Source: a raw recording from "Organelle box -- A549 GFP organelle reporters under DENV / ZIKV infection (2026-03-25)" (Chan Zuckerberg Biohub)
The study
Live A549 human lung adenocarcinoma cells, each well carrying one GFP-tagged organelle marker (NPM1, H2BC21, ACTB, SLC3A2 or G3BP1), were imaged in 3D every 6 h on a spinning-disk confocal in two uninfected wells, one Dengue-infected and one Zika-infected well. The collection allows organelles and cell shape to be compared across conditions.

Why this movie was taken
It is one uninfected control field (well A2) of the H2BC21 set, which has 16 uninfected, 9 Dengue and 9 Zika fields. It was not chosen for any event. Left panel: GFP-H2BC21, a chromatin marker, as a maximum projection that may not span the cells' whole depth; gamma 0.7, and the brightest parts can saturate. Right panel: label-free phase of the same field, one plane, reconstructed from brightfield. Only 4 frames, at 0, 6, 12 and 18 h after the first frame; 0.353 µm per pixel. Cells can move, divide or detach unseen between frames. No correction for bleaching, drift or focus was added. No virus was added to this well.

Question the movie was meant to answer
Without virus, what do the nuclei (number, position, shape, chromatin pattern, brightness) and the cells in phase look like at each time point, and what, if anything, differs between time points?

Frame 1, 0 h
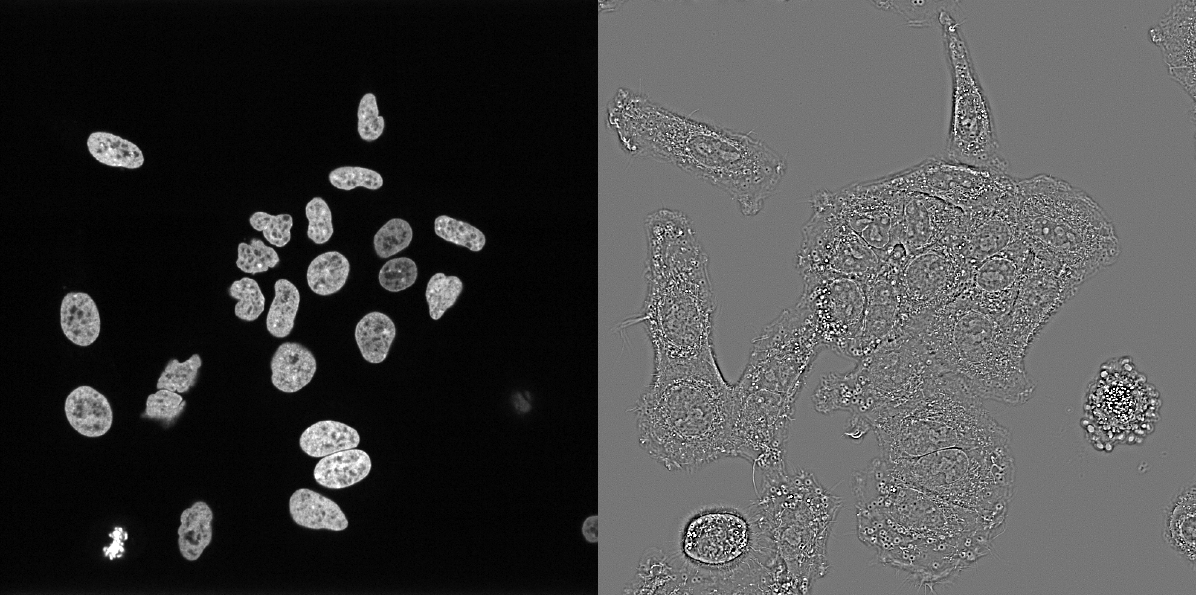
These A549 cells, an epithelial lung cancer line, carry GFP on H2BC21, a core histone packed with DNA into nucleosomes, so the signal maps chromatin. Interphase chromatin fills the nucleus except where nucleoli and other chromatin-poor regions exclude it, and it condenses into chromosomes for division. A549 cultures typically double in about a day, so 18 h should capture growth, but 6 h gaps will hide most mitoses, which last about an hour. With no virus added, this field sets the baseline for nuclear shape, chromatin and cell number against which Dengue and Zika wells can be judged.

The culture is sparse and proliferating. About two dozen interphase nuclei, mostly smooth ovals with dark chromatin-poor holes, belong to spread cells joined in an island, with a few elongated cells around it. One cell at the lower left is in mitosis: its H2BC21 is a compact, intense clump and its body has rounded up in phase, probably in prometaphase or metaphase. Several island nuclei are lobed or indented, so irregular shape occurs here without virus. Two neighbouring nuclei are dimmer, probably from unequal reporter expression. A detached-looking, heavily blebbed cell with only faint H2BC21 is probably dying or dead.

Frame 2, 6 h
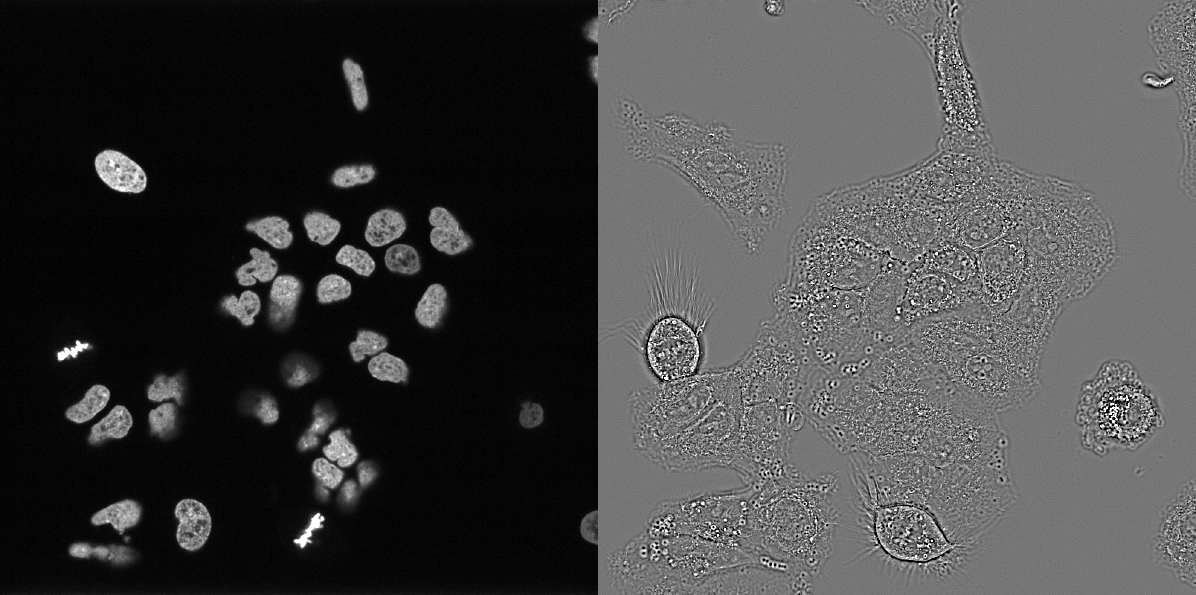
The culture is actively dividing: visible nuclei and mitotic figures rise from 26 to about 35, counting the faint one and those cut by the field edge. About seven divisions account for most of the gain, and two nuclei have entered at the edge. The earlier mitotic cell has probably finished, since two interphase nuclei now lie where it was. One has a small separate H2BC21 body beside it and the other looks dumbbell-shaped, so segregation may have been imperfect. Pairs of smaller nuclei replace several large single ones, including the lower-left oval and three in the island's centre. The two bright neighbours have given way to a cluster of about four smaller, lobed nuclei, so both probably divided too. Cells moved unseen, so these lineages are inferred.

Two more cells are in metaphase: their H2BC21 forms bar-like plates, and their bodies have rounded up, leaving radiating retraction fibres that keep them anchored and mark where they had spread. Each probably came from the nearest large nucleus at 0 h. Some nuclei are blurred, probably lying at another height, so their fine chromatin cannot be judged. Of the two dim neighbours, one has reached typical brightness and one stays dim, so a cell's reporter content can change within hours.

The blebbed cell now has a broader, ruffled margin and a clearer round, dim nucleus, which weakens the earlier dead-or-dying reading.

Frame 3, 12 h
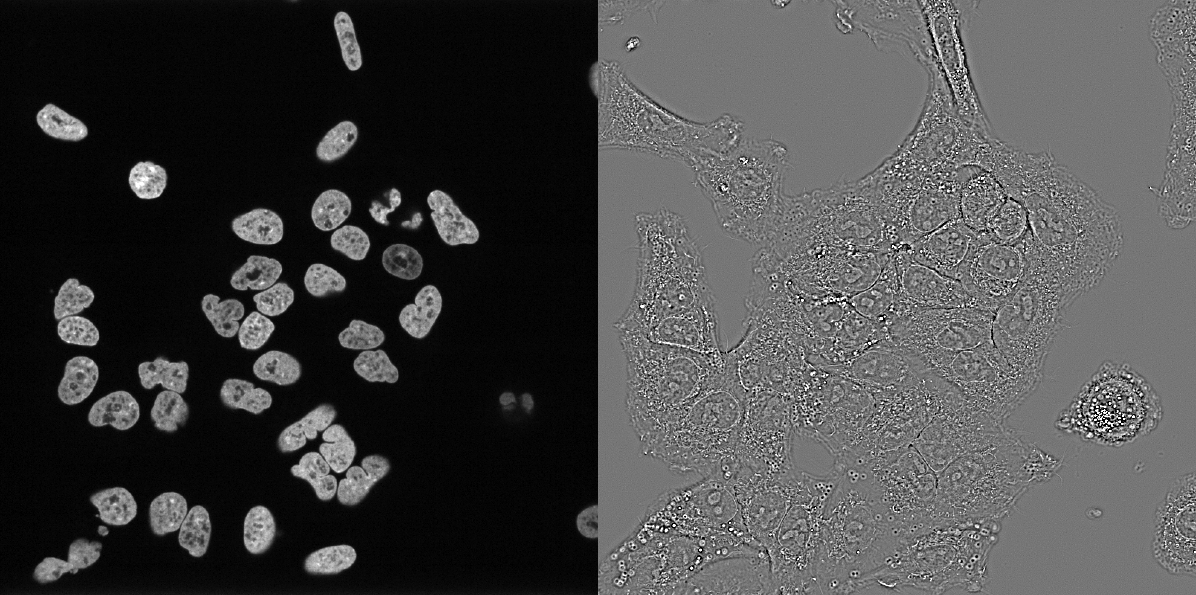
The culture keeps proliferating, with about 40 nuclei or daughter chromatin masses now against about 35 before, from roughly six divisions. Both metaphase cells have probably divided: each plate is gone, two interphase nuclei lie near its position, and the rounded bodies have respread into the sheet. A large nucleus whose chromatin was already coarse and speckled at 6 h, beside the first mitotic pair, has been replaced by two, as has a long one in the island. In the upper island a new division is finishing. Two compact, irregular H2BC21 masses sit in two small, rounded adjoining cells, probably telophase, where the dim nucleus that had brightened lay at 6 h. The isolated bright oval nucleus has given way to two smaller bright ones, probably its daughters, and the nearer cell now touches the island.

Several paired nuclei from 6 h are larger, one pair growing from about 150 to 205 µm² each, with fewer, bigger chromatin-poor holes, consistent with daughters growing and nucleoli merging during interphase. Sharper focus exaggerates this. Lobed nuclei persist, so that shape is not simply a brief post-division state. The small H2BC21 body still lies beside the first pair, so it may be a micronucleus.

The granular cell shows two or so faint chromatin bodies, either lobes of one cleft nucleus partly outside the imaged depth or an abnormal multinucleate state. It extends a protrusion toward the island, which fits a living cell better than a dead one.

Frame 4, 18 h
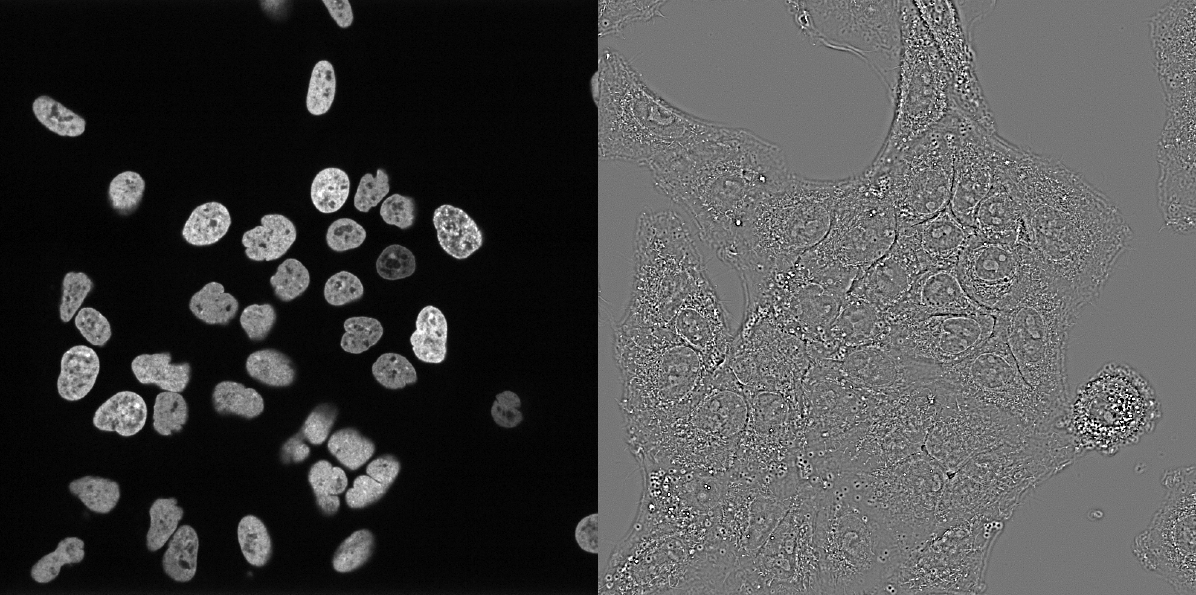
The culture has moved from visible division into interphase growth: about 41 nuclei are present against about 40, and no mitotic figure remains. Nearly every nucleus matches one at 12 h, and the one gained appears at the field's edge, so no new division need have occurred since the telophase pair. This does not show that cycling stopped. The telophase pair has probably finished dividing. Two small, still irregular nuclei lie near its position, and their H2BC21 has spread out around chromatin-poor holes, consistent with chromosomes decondensing and nucleoli re-forming. Their cells have flattened back into the sheet.

About eight nuclei are now large, roughly 185 to 270 µm², with about twice the field's median summed H2BC21. They have probably copied much of their DNA and are loading new histone onto it. One of them, at the island's outer right margin, has much coarser chromatin, like the speckled nucleus at 6 h that gave way to two, so it may be approaching mitosis, but holes persist. The dim nucleus has faded further, from about half the field median at 0 h to about 40%; low reporter synthesis is probable, but bleaching is not excluded. Smoother nuclei lower in the island are blurred, so their lost texture is not evidence of chromatin change.

The upper-left cells, already touching the island, now join it more broadly, probably through spreading and migration. The island's margin has also reached the granular cell. Its faint chromatin now looks like one cleft nucleus with chromatin-poor holes, which weakens the multinucleate and dying readings, though viability is not reported.

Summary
H2BC21 is packed with DNA into nucleosomes, so its GFP signal follows chromatin through the cell cycle. Interphase chromatin spreads around nucleoli, condenses as cells round up for mitosis, then decondenses as daughters flatten. These uninfected A549 cells proliferated and stayed mostly joined in a spreading island. At 0 h 26 nuclei or mitotic figures were visible, including one compact mitotic clump and those faint or cut by the edge. By 6 h there were about 35, with paired small nuclei replacing several large single ones and two metaphase cells held by retraction fibres. By 12 h there were about 40; both plates were gone, probably through division, and a new pair looked like telophase. By 18 h about 41 were present, none mitotic, and the telophase pair had probably become two interphase nuclei. The rise is about 1.6-fold, roughly 13 inferred divisions plus a net gain of about two nuclei across the field edges. That is somewhat slower than a published mean of about 21 h between A549 divisions (PMC4964947), but one small field cannot fix a rate. Lineages are inferred across 6 h gaps.

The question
The movie answers this partly. All four frames show mostly oval interphase nuclei with chromatin-poor holes, in flat, adherent cells; lobed nuclei and unequal brightness also occur without virus. Nuclear number rose from 0 to 12 h and hardly at all by 18 h. Mitotic chromatin and rounded bodies appeared at 0 and 6 h, a probable telophase pair at 12 h, and neither at 18 h. Large, H2BC21-rich nuclei were common at 0 h, were mostly replaced by smaller ones at 6 h, and were common again at 18 h. Nuclei shifted as cells divided and moved; the upper-left neighbours touched the island by 12 h and joined it broadly by 18 h. Fine texture and brightness cannot be compared securely, because focus varies, especially at 6 and 18 h, and bright chromatin can saturate. One field cannot define the whole baseline.

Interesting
1. The cell in mitosis at 0 h may have missegregated chromatin. A small separate H2BC21 body lies beside one probable daughter at 6 and 12 h, with only a faint blurred trace at 18 h, and the other probable daughter looks dumbbell-shaped at 6, 12 and 18 h. The body could be a micronucleus or a fragment of a lobed nucleus. Confidence is moderate that it is a separate body, low for its origin; imaging every few minutes with DNA, centromere and lamin labels would test it.

2. Division came as a wave: about seven, six, then no new divisions in successive intervals. The nine nuclei with most summed H2BC21 at 0 h had all probably divided by 12 h, and about eight similarly rich nuclei are present at 18 h, so the pause probably separates two partly synchronous rounds. A second field of this well and one of the other uninfected well contain mitotic figures at 18 h, which argues against a culture-wide arrest from light or medium; local crowding remains possible. Confidence in the pause is moderate to high, in synchrony moderate. Pooling the 16 uninfected fields and adding a cell-cycle reporter would test it.

3. The granular cell persisted for 18 h with faint chromatin, remodelled its margin and was reached by the island. Its single cleft nucleus with chromatin-poor holes at 18 h favours a stressed, low-expressing but living cell over one dying slowly. Persistence is clear, viability not reported; annexin V, a membrane-permeability dye and a separate DNA stain would distinguish these.

